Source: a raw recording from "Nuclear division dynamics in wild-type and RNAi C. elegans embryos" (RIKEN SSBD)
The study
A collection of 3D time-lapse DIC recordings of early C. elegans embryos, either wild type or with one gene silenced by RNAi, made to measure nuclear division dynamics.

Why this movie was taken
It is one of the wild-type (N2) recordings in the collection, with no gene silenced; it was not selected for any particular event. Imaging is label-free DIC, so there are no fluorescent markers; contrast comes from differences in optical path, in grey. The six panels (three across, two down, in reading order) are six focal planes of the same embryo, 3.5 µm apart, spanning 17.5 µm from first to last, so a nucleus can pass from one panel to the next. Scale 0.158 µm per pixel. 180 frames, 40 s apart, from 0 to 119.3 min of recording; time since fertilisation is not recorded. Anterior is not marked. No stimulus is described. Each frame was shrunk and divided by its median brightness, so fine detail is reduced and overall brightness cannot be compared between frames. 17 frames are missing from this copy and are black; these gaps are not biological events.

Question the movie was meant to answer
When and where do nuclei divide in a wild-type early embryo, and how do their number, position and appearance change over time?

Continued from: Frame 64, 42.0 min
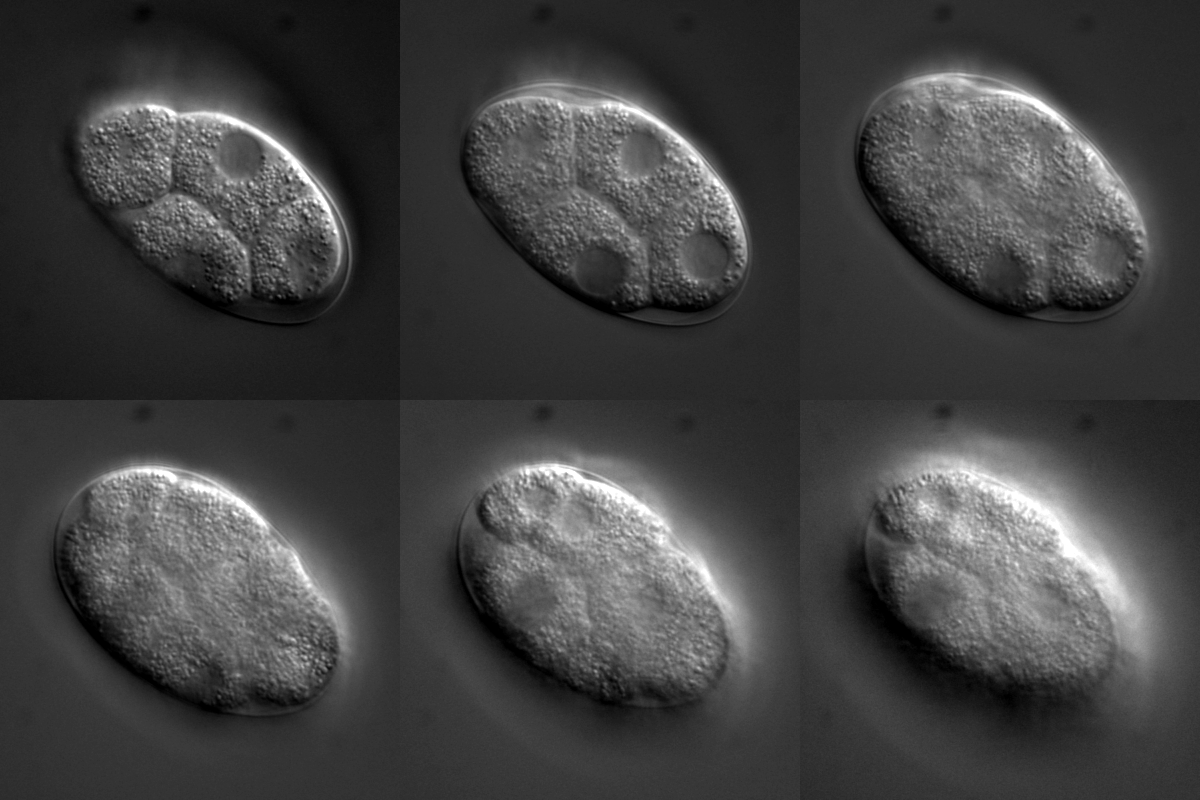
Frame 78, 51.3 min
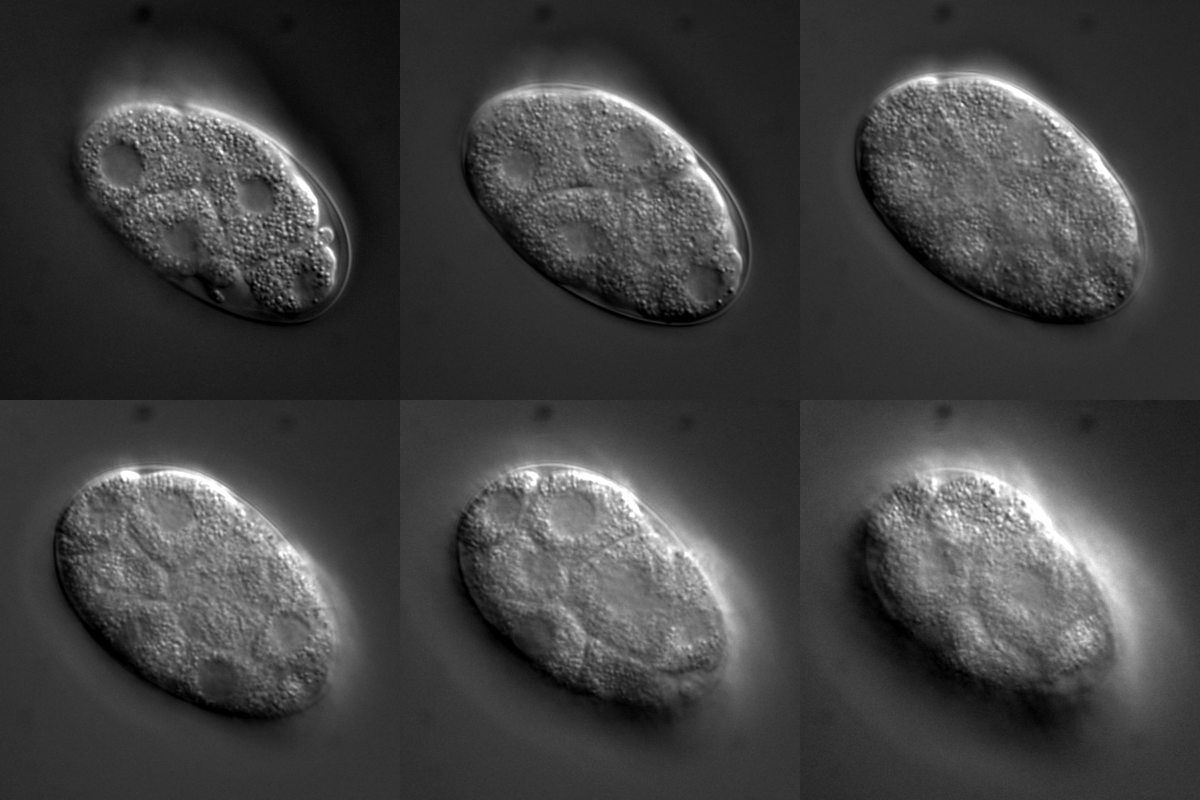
The four AB granddaughters undergo another nearly synchronous mitosis, carrying the embryo from eight cells to twelve. Their nuclei remain round at 43.3 min, but their outlines blur or vanish by 45.3–46.7 min, consistent with envelope breakdown. A deep cleft opens between AB-derived cells in the second and third planes by 47.3–48.0 min, and at the anterior tip an ABa-derived cell rounds away from its neighbours. Smooth, mostly smaller nuclei reappear by 50.0–51.3 min at more positions, both shallow and deep. Some partitions remain obscure, so twelve is the expected count rather than a direct one.

The other cells stay in interphase, showing each lineage's own clock. At the posterior end C keeps a smooth nucleus in the first two planes that grows throughout, and the small P3 keeps one in the fifth plane. E, beside P3, has a round nucleus there too. Just anterior to E, a deep cell contains a very large clear nuclear area, which fits MS preparing for its later mitosis.

Two small protrusions bulge from the anterior surface at 50.7–51.3 min, probably cortical blebs. The AB cells then pack together again, smoothing the cleft and probably reflecting cortical relaxation and renewed adhesion.

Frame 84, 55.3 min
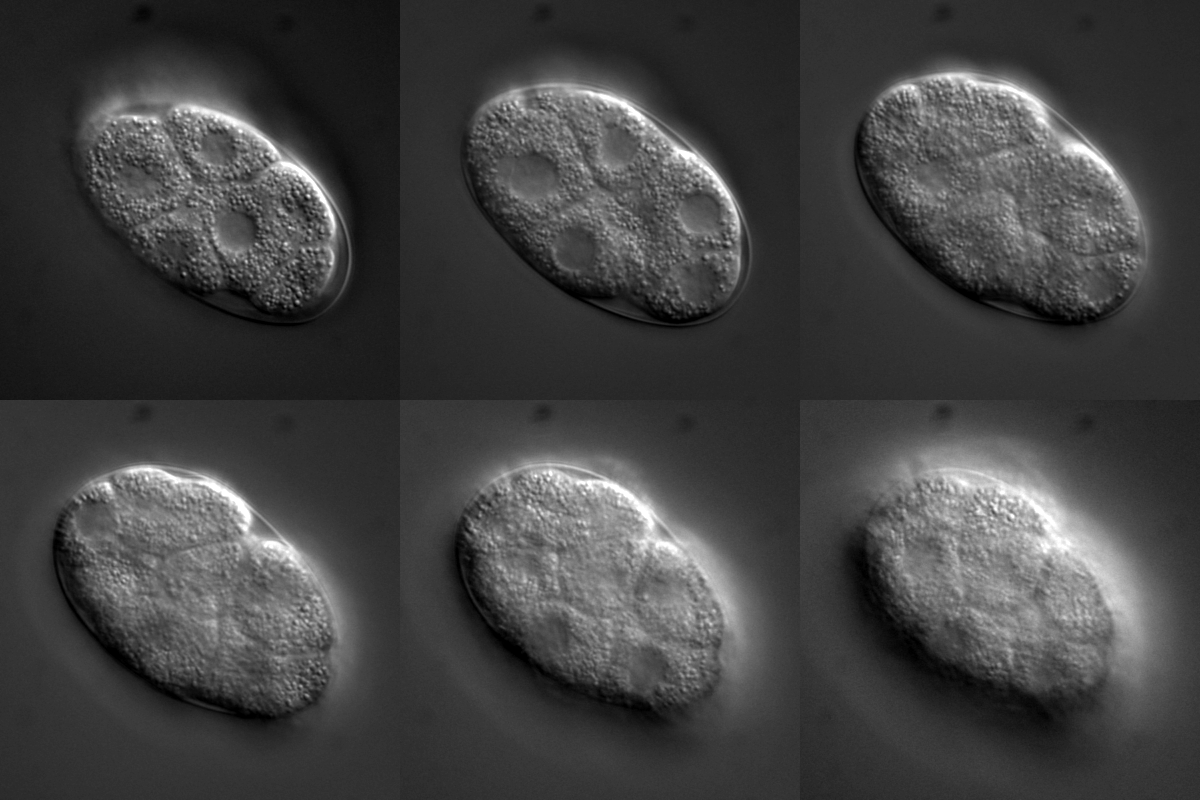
MS divides and E enters mitosis, while the newly formed AB great-granddaughters remain in interphase. MS, the deep cell in front of E, loses its very large nuclear outline by 52.7 min and holds an elongated clear zone along the anterior–posterior axis at 54.0 min. A partition then cuts across it in the fourth plane by 54.7 min and is distinct by 55.3 min, separating MSa from MSp. E, at the posterior end beside P3, keeps a round nucleus until 53.3 min; it elongates and blurs at 54.0 min and becomes a streaky clear zone, consistent with envelope breakdown and spindle assembly. MS leading E by about two minutes fits known wild-type order. A deep notch opens at 54.0 min where the boundary between E and MS meets the surface, so mitotic rounding explains it better than a new furrow.

The embryo also rolls about its long axis again. One anterior, AB-derived nucleus rises from the fourth plane to the second, while nuclei on the opposite, dorsal flank sink by about a plane, probably as rounding cells change the packing. This roll runs opposite to the turn at 39–41 min and partly undoes it. C's nucleus and the shallow AB nuclei stay smooth and round.

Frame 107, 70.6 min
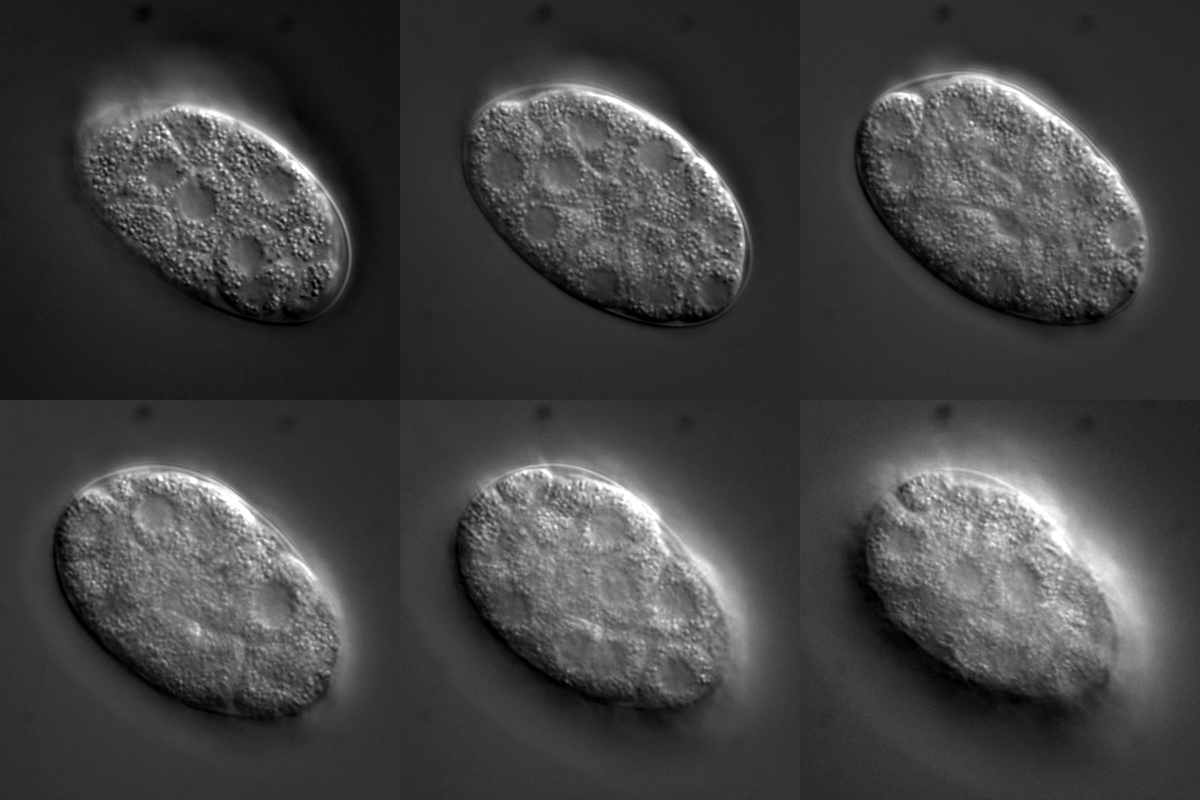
The lineages divide in turn: E, then C, then all the AB cells together, then probably P3. E's cortex furrows at 56.0 min and a partition separates Ea from Ep by 56.7 min. C follows at the posterior end: its nucleus in the second plane blurs at 58.0 min, its cell elongates, and by 60.0–60.7 min a boundary separates two daughters with small new nuclei. In the fifth plane at 60.6 min, paired nuclei flank a boundary between MSa and MSp.

The eight AB cells, still with large, round nuclei at 62.0 min, then divide almost synchronously. Their nuclei blur at 63.3–64.0 min, furrows cut in at about 64–65 min, and small, smooth nuclei are back by 66–68 min, in both shallow and deep planes. The daughters of E and C keep clear nuclei throughout. Without intervening growth, each division roughly halves cell volume, which helps explain the smaller nuclei.

P3's nucleus becomes a streaky zone by 65.3 min, and a small, round cell appears at the posterior end in the deepest plane by 66.7 min, probably the germline cell P4 beside its sister D. The lineage would then stand at about 24 cells. In other work gastrulation starts at 26 cells (PMC3583717); no ingression is evident here.

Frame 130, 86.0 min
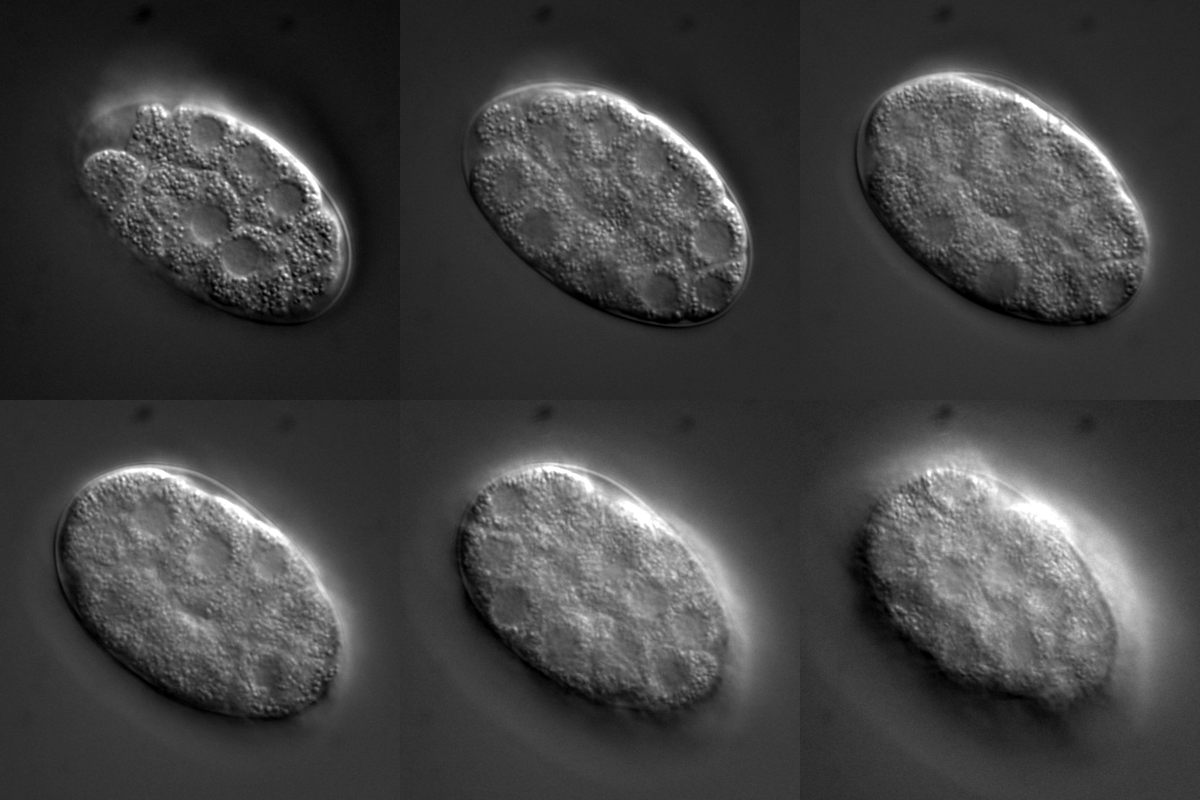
Most AB-derived cells stay in a long interphase while the MS and C daughters divide and the gut precursors begin to move inward. Many nuclei stay smooth and round, and several grow. Two deep, anterior-ventral nuclei, MSa's and MSp's by position, blur at 74.7–76.0 min; one cell rounds up at the surface, streaky zones replace the nuclei by 76.7–77.3 min, and new nuclei stand there by 79.3 min. That is about 22 min after MS cleaved, matching the known 22–24 min cycle of these cells (PMC4152275). Ea and Ep, side by side in the fourth plane on the posterior ventral flank, keep their nuclei, as expected from their extended cycle.

Ea's nucleus holds its distance from the surface until 77.3 min, then moves about 3 µm inward by 86.0 min. Cells over it also draw away from the eggshell. This is probably the start of gastrulation, in which Ea and Ep ingress first. The nucleus stays in the same focal plane, which argues against a roll.

At the posterior end, two large nuclei in the second plane, those of C's daughters, persist to 84.0 min but have lost their outlines by 85.3 min, and a shallow cell there bulges from its neighbours by 86.0 min. Anterior AB nuclei remain sharp, so C's daughters enter mitosis ahead of the next AB round.

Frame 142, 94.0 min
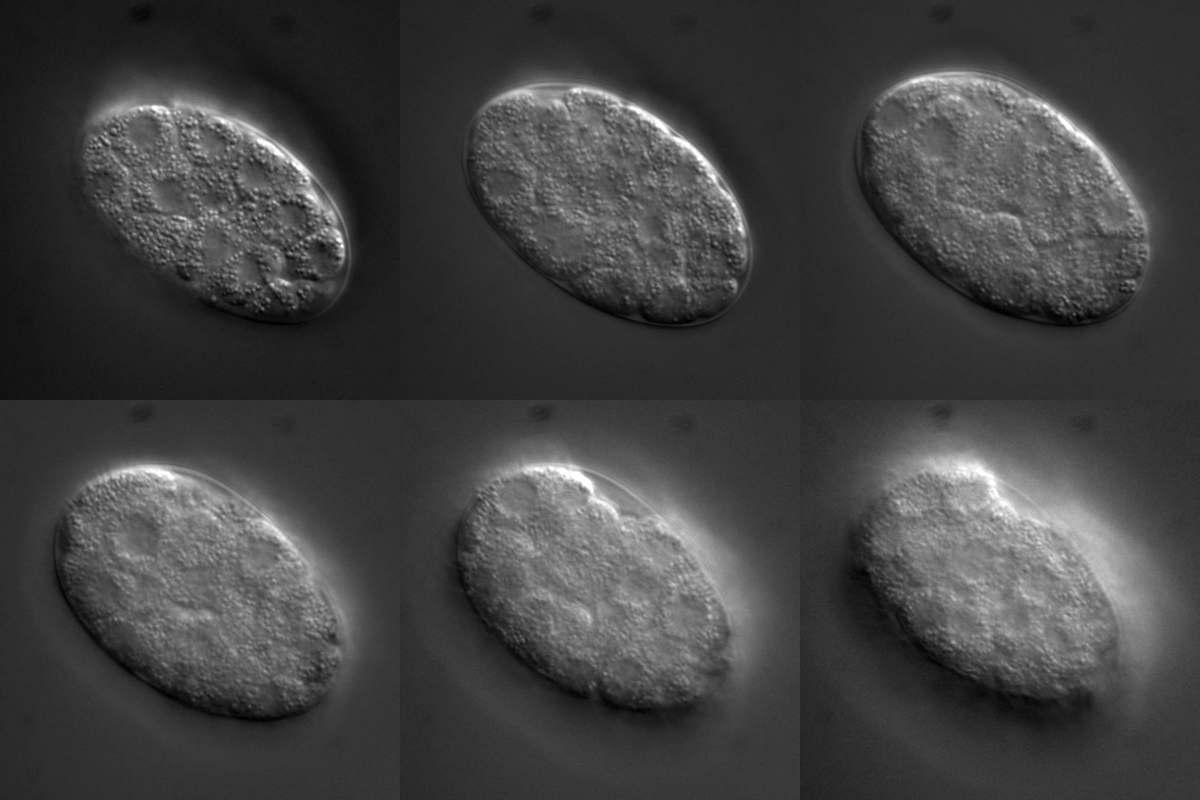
C's daughters finish dividing at the posterior end, and the sixteen AB cells follow with a nearly synchronous round, while Ea continues inward. The bulging posterior cell packs back against its neighbours by 88.6 min. AB nuclei in the anterior and middle of the embryo stay sharp through 90.0 min and most blur or vanish between 90.7 and 92.6 min, as expected when envelopes break down. By 94.0 min altered partitions and granular cytoplasm, with small clear patches in places, replace the large nuclei. The C lineage therefore leads this AB round by about six minutes.

Ea and Ep stay in interphase as the AB nuclei vanish. Ea's nucleus moves about 2 µm farther in by 92.6 min, nearly 5 µm since the movement began, and Ep's has shifted by about 3 µm over the same time, while a neighbouring flank nucleus in the same plane keeps its depth. Outside Ea, a cleft deepens from 86.6 min where surface cells stand off the eggshell, and by 90.6–92.0 min cells from either side press together over it. This is best read as the gut precursors' ingression; in other work they internalize by apical actomyosin constriction (PMC10081768), which unlabelled DIC cannot show. Ea's nucleus then loses its outline at 94.0 min, perhaps entering mitosis once inside, though a change of depth is also possible.

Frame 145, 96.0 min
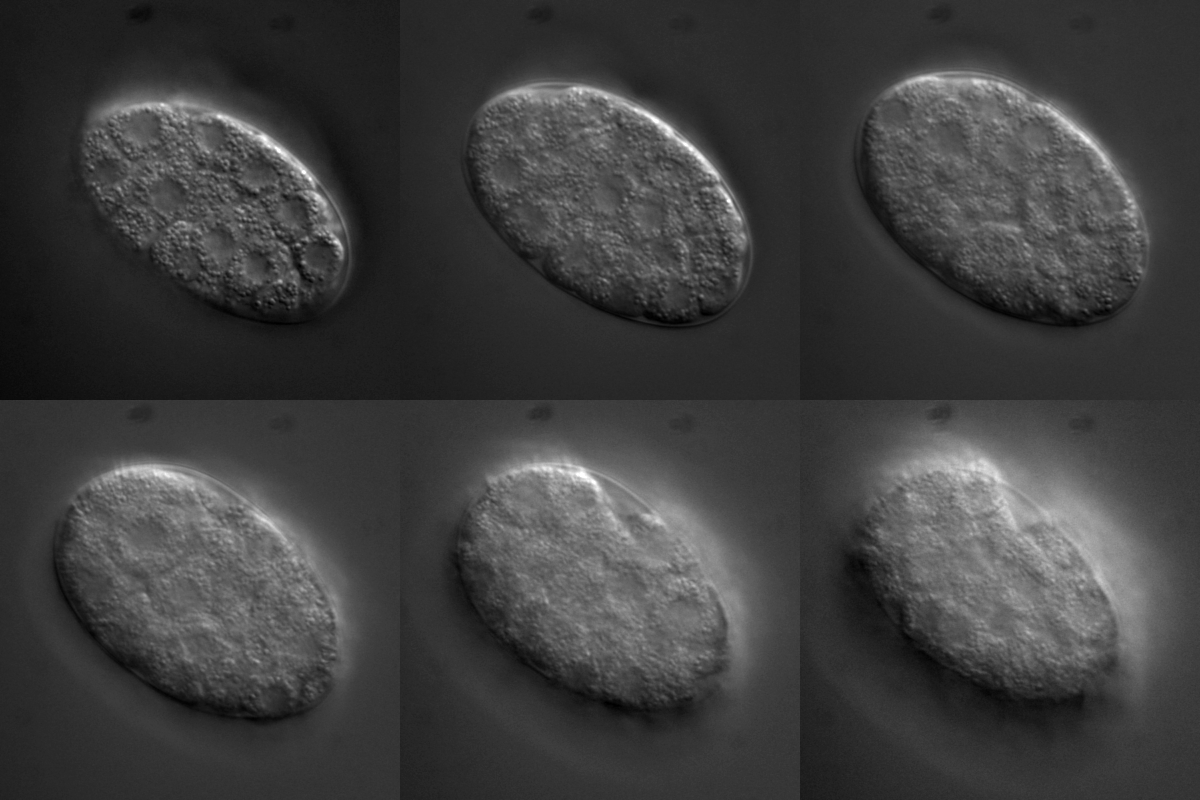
The shallow cells are leaving mitosis and rebuilding interphase nuclei. In the first plane, patches that were irregular at 94.0 min become rounder and better outlined by 95.3–96.0 min, including at the anterior end, as expected when new envelopes exclude granules and import material. Small, smooth nuclei also appear mid-embryo in the second plane. This supports the earlier reading that the AB round spread through most of the embryo.

Deeper cells are less settled. Ep's nucleus, on the posterior ventral side in the fourth plane, is clear until 94.6 min and broader and less sharply outlined by 96.0 min. With Ea's outline already gone, the two gut precursors may be entering mitosis about 40 min after their birth, which matches their known 40–42 min cycle (PMC4152275). An anterior-flank nucleus in the fifth plane persists.

The cleft in the deep ventral flank narrows to a wedge: its lobed edge straightens, while the cell on its anterior side spreads toward the eggshell. Neighbours closing over the ingressing gut precursors would look like this, and post-mitotic relaxation and adhesion probably add to it.

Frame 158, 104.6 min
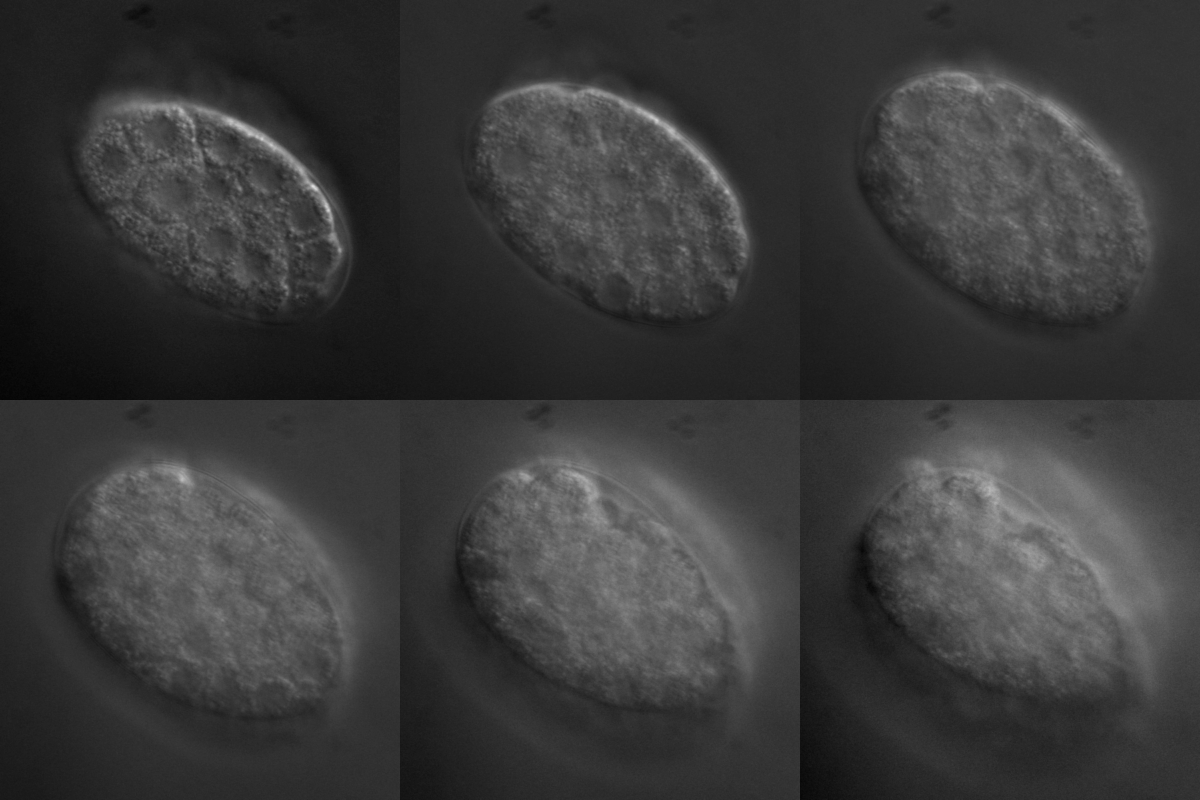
Shallow cells stay mainly in interphase, while deep-flank cells keep changing shape around the cleft. In the first plane, smooth nuclei persist, and by 104.6 min one nucleus in the posterior half is especially large, consistent with nuclear growth after the last mitotic round. Cell boundaries also become sharper: between 102.0 and 104.6 min, one runs inward from a notch in the posterior ventral flank. Tension or rounding at an existing contact could produce this, as could a new furrow, so I would not call it a division.

The cleft in the two deepest planes does not close, so the narrowing noted earlier was not the start of steady sealing. Its edges change from a wedge to rounded lobes, and by 103.3–104.6 min cells have drawn away from a longer stretch of eggshell. The cleft lies on the ventral side over the place where Ea and Ep moved in, so continuing gastrulation is the likeliest cause, with cortical contraction and changing adhesion shaping the lobes. No further cell can be followed inward here. Deep nuclei become harder to see as image contrast drops, so their fading cannot be read as envelope breakdown.

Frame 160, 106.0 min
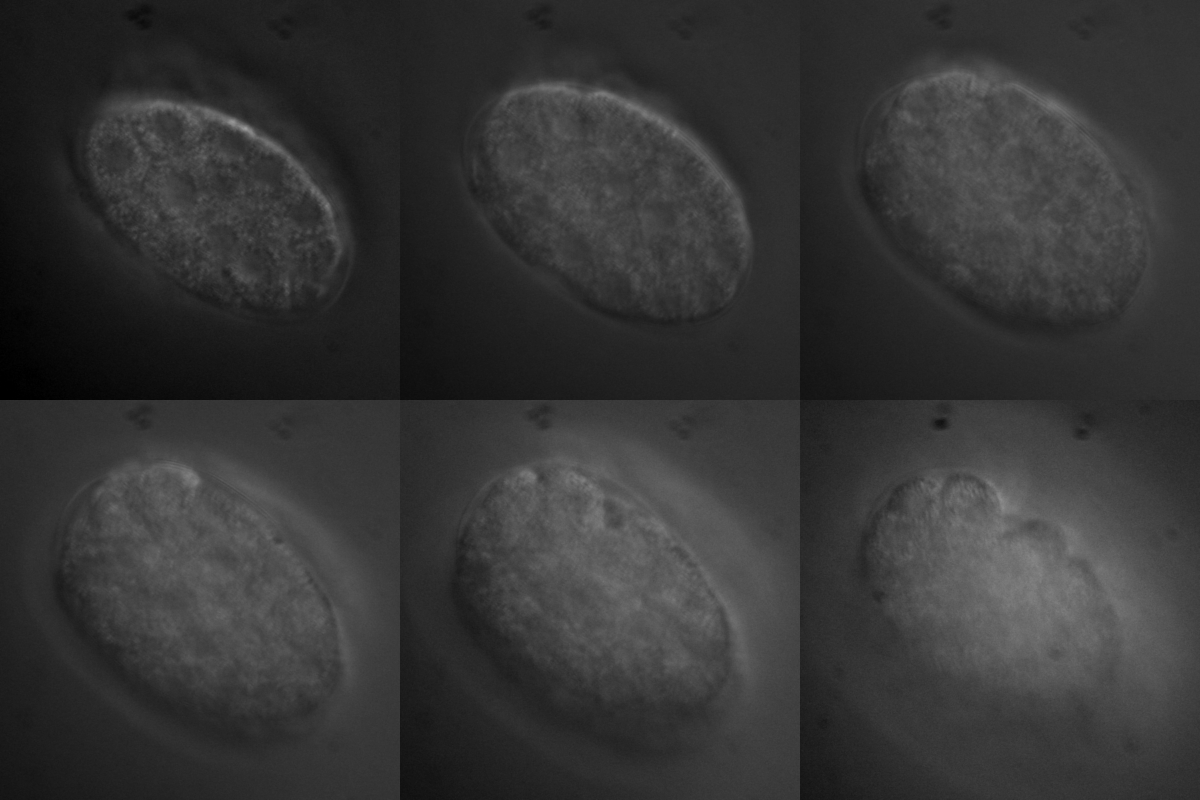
The embryo shows no division I can confirm. Its deep ventral-flank cells remain partly detached from one another and from the eggshell. In the deepest plane the cleft changes little up to 105.3 min, and at 106.0 min at least three rounded lobes line that flank. Fixed specks in that plane sharpen as the tissue blurs, so focus or optics shifted and the lobes should not be read as cells rounding within 40 s.

The notch between the posterior lobe and its neighbour is also present in the fifth plane, so the gap has real depth. Cortical tension and weak contact there probably keep the cells domed while gastrulation movements continue, but no cell is seen moving inward in this interval.

Shallow cells keep smooth interphase nuclei through 105.3 min. At 106.0 min a nucleus near the posterior end is still round while many others and the flank boundary fade. With contrast falling in every plane, this is not evidence of synchronous envelope breakdown.

